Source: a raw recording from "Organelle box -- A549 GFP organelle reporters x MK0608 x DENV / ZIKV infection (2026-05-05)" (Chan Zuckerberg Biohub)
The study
Live A549 human lung adenocarcinoma cells carry one GFP organelle marker and one mCherry virus reporter. They are left uninfected or given dengue or Zika virus, with MK-0608 (an inhibitor of viral genome replication) or its solvent DMSO, and imaged in 3D every 6 h by spinning-disk confocal.

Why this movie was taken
It is one field of an uninfected well with 30 µM MK-0608, a drug control beside uninfected/DMSO (E2) and Zika/DMSO (E4) wells. It was not chosen for what it shows. Top left: GFP-SEC61B, an endoplasmic reticulum marker. Top right: label-free phase, one plane. Bottom left: mCherry pAL17, a Zika translocation sensor; from general knowledge, such sensors sit in the ER and move into the nucleus once viral protease cuts them. Bottom right: merge, GFP green, mCherry magenta. Four frames, 0, 6, 12 and 18 h after the first; 0.353 µm per pixel. GFP is a maximum projection that may not span the whole cell depth; the mCherry projection is not stated. Gamma is 0.7, bright parts can saturate, and bleaching, drift and focus are uncorrected. Cells can move, divide or detach unseen between frames. Fields of one well may overlap and are not independent replicates.

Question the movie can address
In uninfected cells with MK-0608, do the ER marker, the sensor's distribution and the cells' shape or number change over 18 h, or stay the same?

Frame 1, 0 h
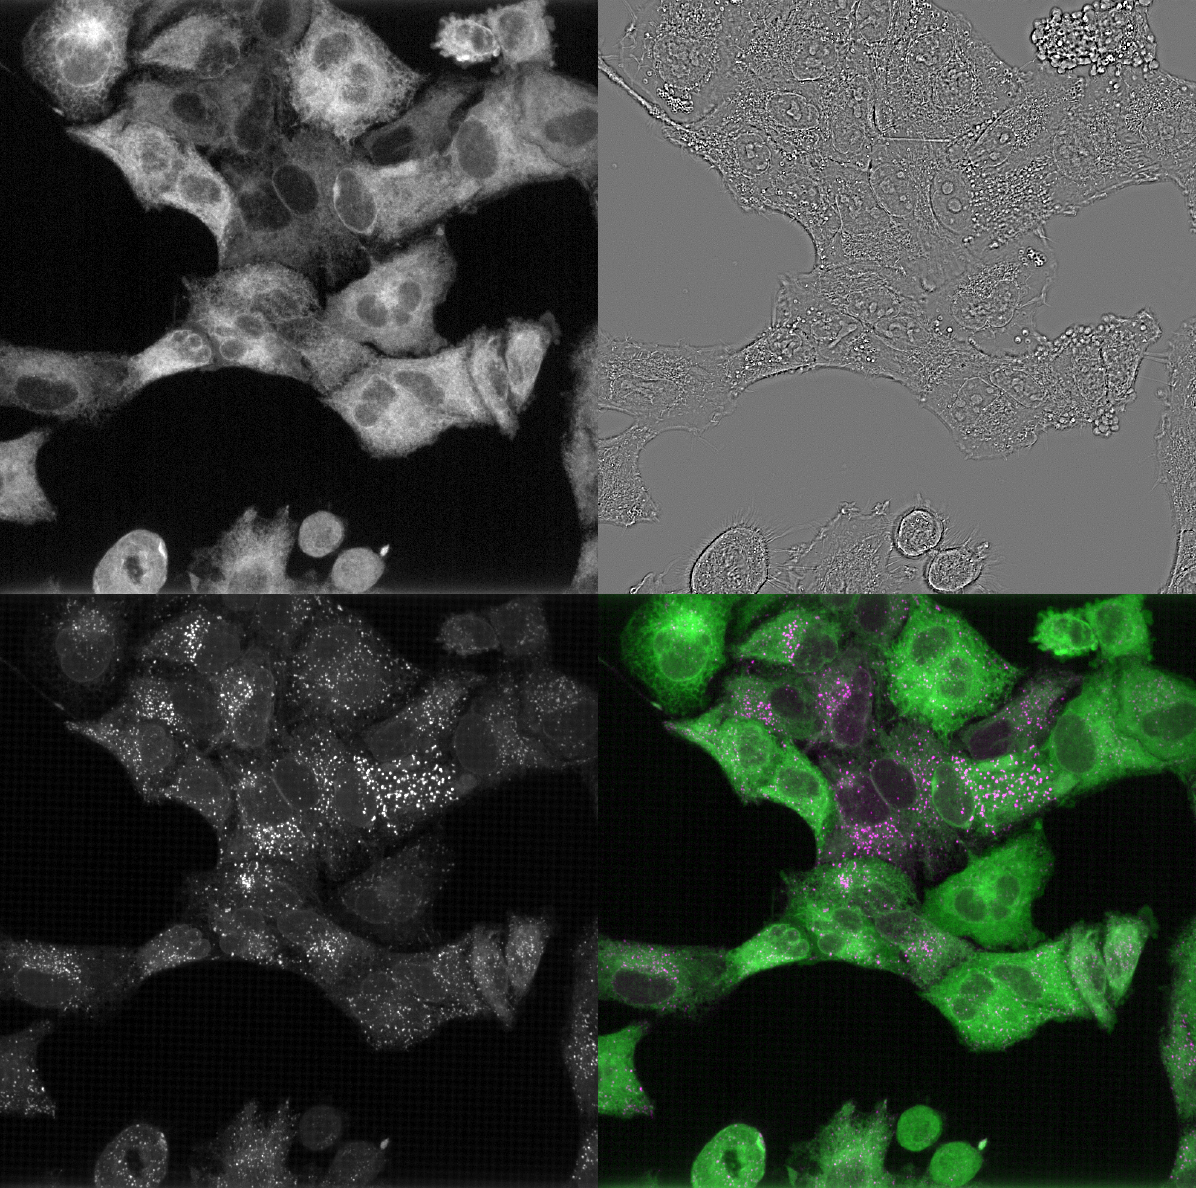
These A549 cells are epithelial-like cancer cells that spread on the substrate, join into sheets and divide. SEC61B belongs to the channel that passes new proteins into the ER, so its GFP tag outlines the ER network and the nuclear envelope, which is part of the same membrane. The Zika sensor should stay outside the nucleus unless viral protease cuts it. No virus is present here, and MK-0608 targets the viral RNA polymerase, so the well tests whether the drug alone disturbs the ER, sensor or growth.

At the start, most cells are flat and joined in an island with bare substrate around it. Their ER fills the cytoplasm, fine and reticular at thin margins, and rims nuclei that are often lobed. SEC61B level differs widely between neighbours, probably reflecting uneven expression. The sensor sits mostly in cytoplasmic puncta, often clustered beside the nucleus. These may be lysosomes, where mCherry resists degradation, or aggregates. The cell with the brightest puncta already has coarsely granular cytoplasm in phase, beside a smooth nucleus. Most nuclei also carry faint diffuse sensor signal, about as strong as the cytoplasm between puncta, a baseline that uncut sensor or out-of-focus light could explain.

Three cells below the island have rounded up on retraction fibres; one excludes ER from a central patch, so it is probably in mitosis. The other two lie side by side, the clearer one about 16 µm across, and may be new daughters. Blebbed pairs at the upper right and at the island's right tip are contracted but keep outlined nuclei, so they may be finishing division or stressed.

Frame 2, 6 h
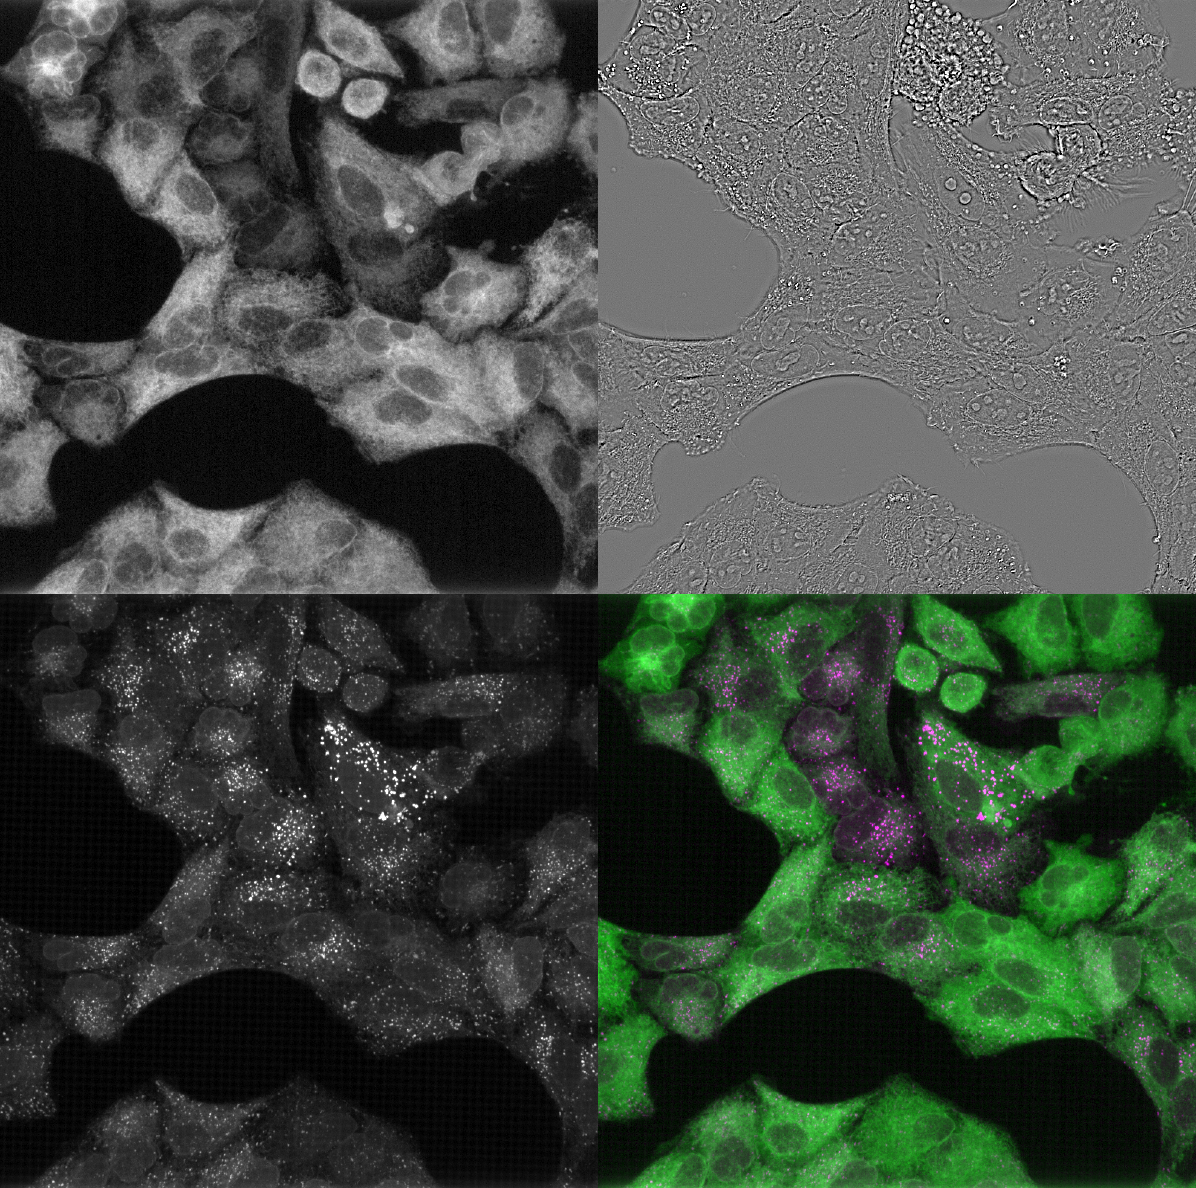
The uninfected cells keep spreading, and probably dividing, under MK-0608. Their cover of the substrate has risen from about 63% to 78% of the field. The three rounded cells and ragged neighbour below the island have given way to a flat sheet of several cells. This fits mitotic exit and respreading, though others may have crawled in. The island has also joined the cells to its right. Both blebbed pairs, at the upper right and at the right tip, are replaced by flat cells with smooth nuclei, so they may have been daughters respreading after division.

Cell rounding continues elsewhere. Near the top, where a broad cell with several or lobed nuclei lay, two bright round cells about 16 µm across now lie with a spindle-shaped cell in a heavily blebbed cluster. The spindle-shaped cell keeps a smooth oval nucleus. Blebbing and rounding fit both the end of division and cell death, and one frame cannot separate them. Two more cells nearby have contracted on retraction fibres.

SEC61B still outlines a reticular ER and intact nuclear envelopes. One cell appears to keep its lobed nucleus, suggesting a stable abnormality. The sensor remains mostly punctate, with no clear shift into nuclei. In the brightest sensor cell the puncta are no larger overall, though some have clumped; its coarse granularity in phase has eased, and dense SEC61B bodies have appeared beside its nucleus, perhaps ER aggregates or engulfed debris.

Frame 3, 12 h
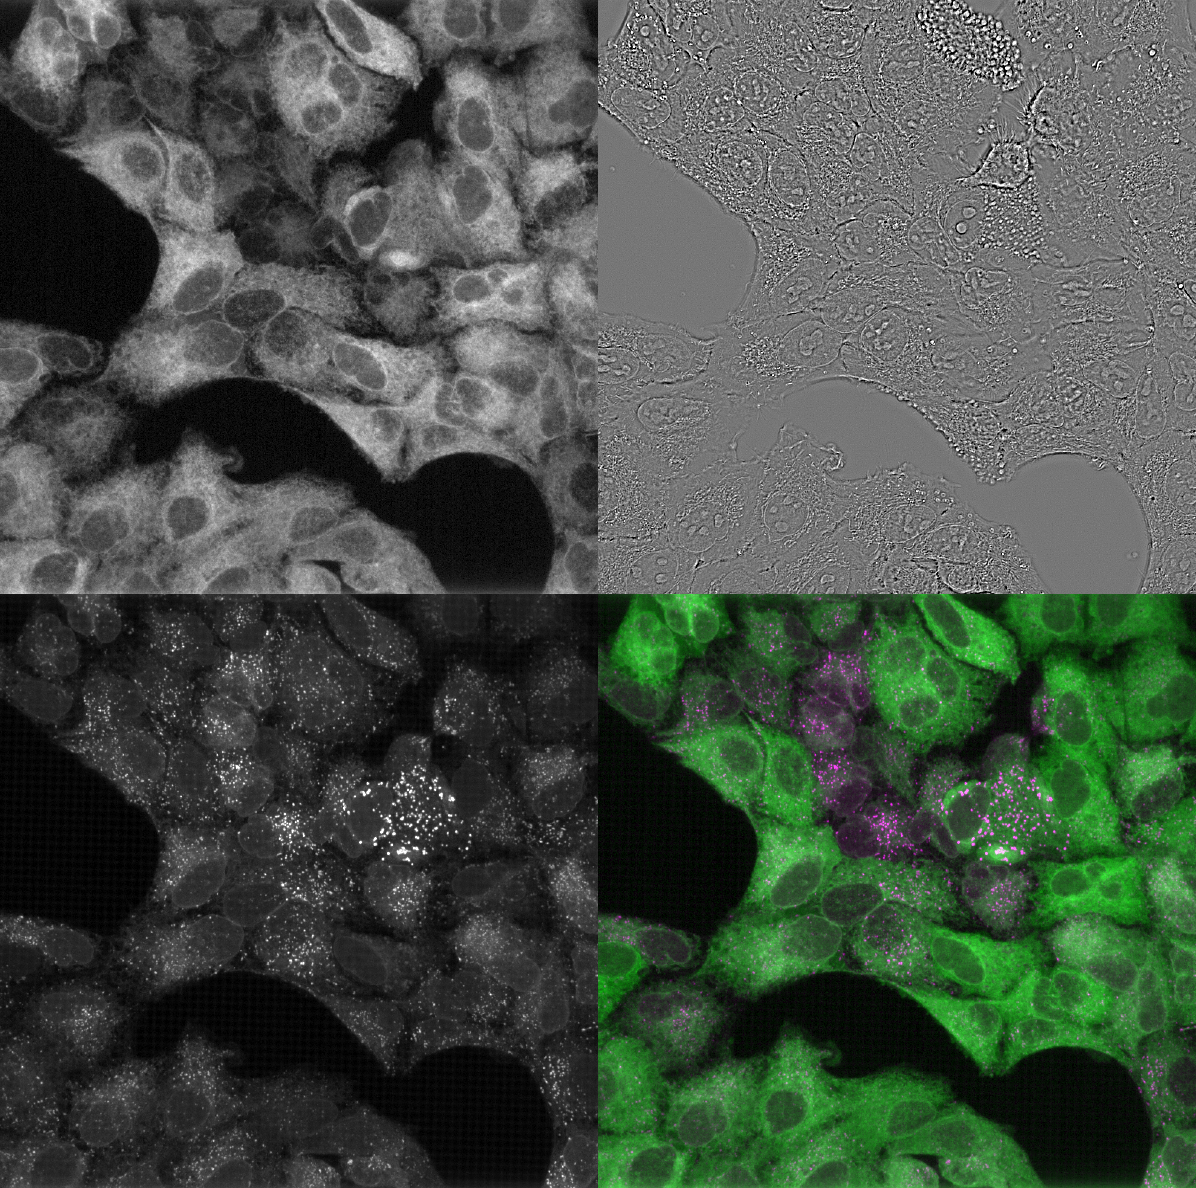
The uninfected cells keep filling the substrate under MK-0608, now covering about 86% of the field, and most retain a normal-looking ER. The lower sheet has advanced with a ruffled front and met the island on the left, while the gap among the cells at the upper right has largely closed. Spreading and migration could explain this; division probably contributes. Two contracted cells on retraction fibres still stand at the edge of the upper-right gap.

The two round cells near the top are gone, and a broad, flat cell with three nuclei and a small micronucleus lies there, with no visible boundary between the nuclei. The round cells may have been daughters that failed to separate and respread as one, or the multinucleate cell seen at the start may have moved back in. The neighbouring spindle-shaped cell is still heavily granular and blebbed in phase but keeps a smooth nucleus, which argues against death.

The brightest sensor cell, recognisable by its two round nucleoli, is coarsely granular again, much as it was at the start, so this texture comes and goes. Vesicles, contraction or a change of focus could each produce it. Its ER is thickened around the nucleus, one dense SEC61B body carrying sensor puncta lies close by, and its other puncta are spread widely. Its nuclear envelope looks intact. Elsewhere the sensor remains cytoplasmic and punctate, with no clear nuclear shift.

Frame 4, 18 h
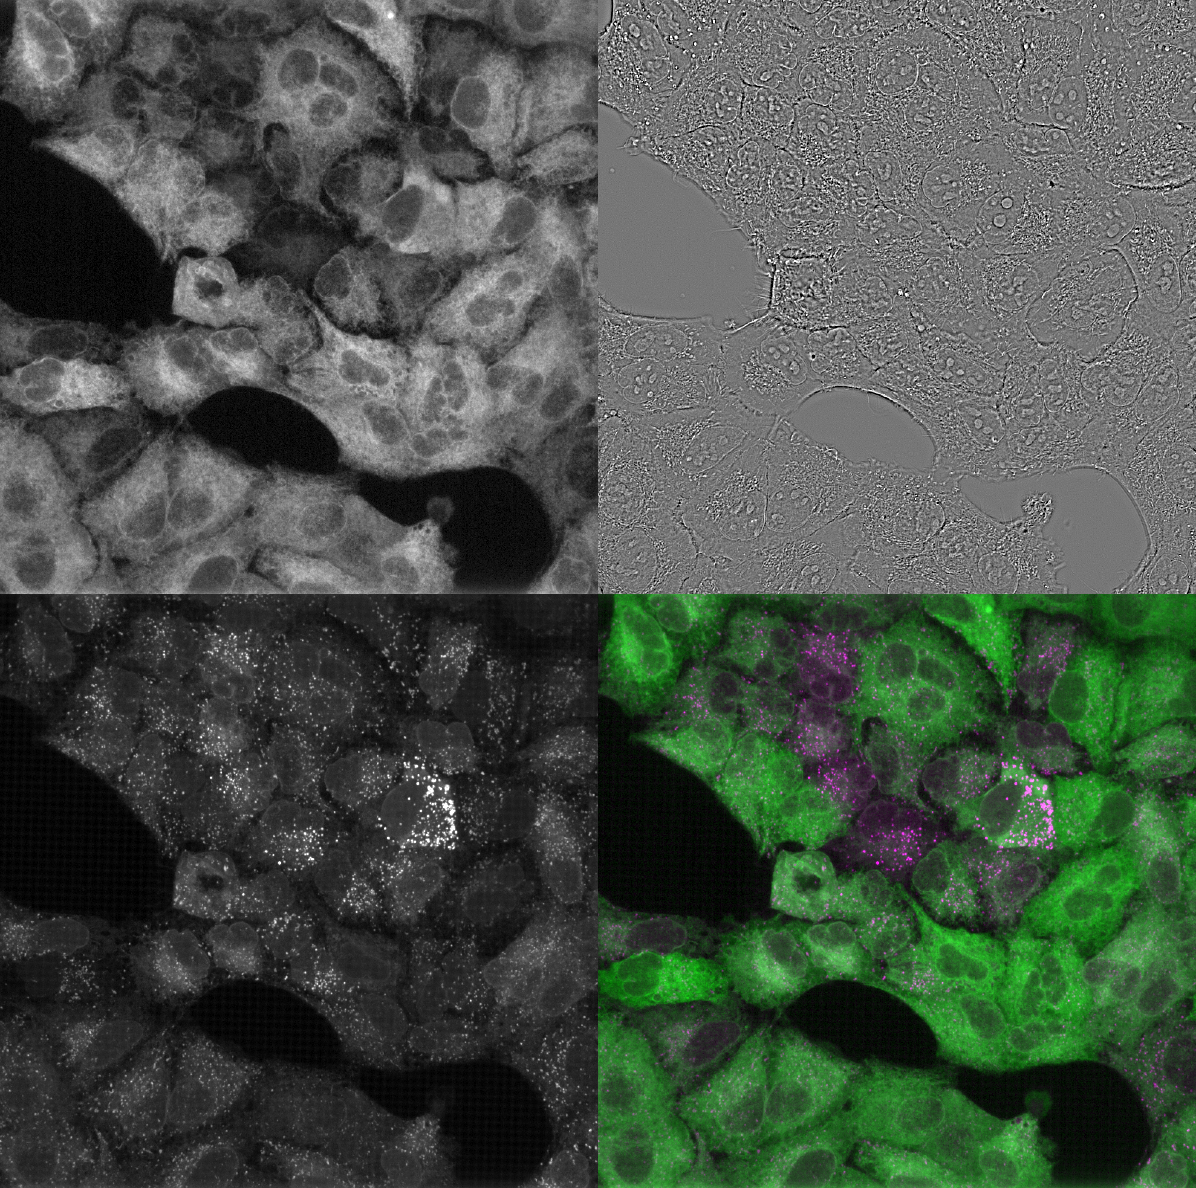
The uninfected cells are still closing the sheet under MK-0608, and probably still dividing. They now cover about 90% of the field. The lower sheet has fused with the island, splitting the gap between them into two smaller pockets; the bare area to the island's left remains. Flat cells now fill the upper-right gap where contracted cells stood on retraction fibres. They probably respread, perhaps after division.

At the island's left edge, one cell has contracted into a compact, angular body on retraction fibres. SEC61B and the sensor are excluded from an irregular central patch without a nuclear rim, so this is probably mitosis, with chromosomes displacing the ER.

The brightest sensor cell survives with a smooth nucleus, now polygonal and fitted among its neighbours. Its puncta crowd the side away from the nucleus, its coarse granularity has eased for the second time, and the dense SEC61B body is no longer distinct. The cell therefore passes through these states without dying.

Elsewhere the ER stays reticular and the sensor remains punctate without a clear nuclear shift. The broad cell near the top keeps its three nuclei, and another cell near the lower margin has a strongly lobed or fragmented nucleus, so division errors are probably common in this line. This field shows no clear drug toxicity.

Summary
A549 cells spread, crawl, probably divide and join into a sheet, while SEC61B-GFP marks their ER and nuclear envelope. The sensor is expected to stay outside the nucleus unless viral protease cuts it; these cells are uninfected.

At 0 h the cells formed a flat island covering about 63% of the field, with rounded cells below it, one probably in mitosis, and two blebbed pairs at its edges. By 6 h flat cells occupied all three places, and the island had joined cells to its right. At 12 h the lower sheet advanced with a ruffled front and met the island. By 18 h cells covered about 90%, two small pockets and a gap on the left remained, and another cell was probably in mitosis. Division is inferred from cell shape and ER exclusion; no division was followed to completion, and migration may explain part of the filling.

The ER stayed reticular in most cells and the sensor stayed largely in cytoplasmic puncta. One cell with very bright puncta was coarsely granular at 0 and 12 h and smoother at 6 and 18 h, and stayed attached throughout.

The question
Largely answered for strong effects. Most cells keep a reticular ER with intact nuclear rims, and mean SEC61B brightness over the cells is the same at 0 and 18 h. The sensor keeps about 73 puncta per 1000 µm² of cell area, and its nuclear signal stays at about 0.9 of the surrounding cytoplasm. Cell shape and coverage do change: separate groups become a nearly continuous sheet, and the cells in view rise from roughly 30 to roughly 50 by eye.

Two DMSO fields show the same punctate sensor and reticular ER. Their coverage rose from 45 to 63% and from 68 to 85%, while two other drug fields went from 63 to 94% and from 84% to nearly full. Filling is therefore not visibly slower with the drug, although starting densities differ and there is only one well of each. In a Zika field at 18 h the sensor fills many nuclei, about seven times brighter than the nearby cytoplasm in ten nuclei chosen to include bright ones, and SEC61B gathers in dense bodies beside them. The sensor can therefore respond in these cells, and its stillness here is meaningful. Small changes in growth or ER structure remain untested.

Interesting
1. Neighbouring cells with low SEC61B but prominent sensor puncta recur in the upper island in all four frames. Similar cells appear in DMSO fields, so the drug is not needed. They may be a clone that inherited its expression levels, or cells that migrated together. The pattern is clear; the cause is a guess. Lineage tracking and sorting, then regrowing low and high cells, would test it.

2. In the brightest sensor cell, dense SEC61B bodies lie beside the nucleus at 6 and 12 h and are not distinct at 18 h. Zika-infected cells also gather SEC61B beside the nucleus, but here the sensor stays out of the nucleus, so infection is not the likely cause. ER-phagy, aggregation or engulfed debris could explain it. Confidence in the mechanism is low, and saturated sensor puncta may exaggerate overlap. Lysosomal dye, LC3 and bafilomycin, imaged in single planes, would help.

3. A broad cell with several or lobed nuclei sits near the top at 0 h, two round cells and a spindle-shaped one lie there at 6 h, and a broad cell with three nuclei and a micronucleus lies there at 12 and 18 h. Failed cytokinesis is possible, but so is cell replacement; confidence is low. Imaging every 5–10 minutes with DNA and membrane labels, in drug and DMSO, would decide.

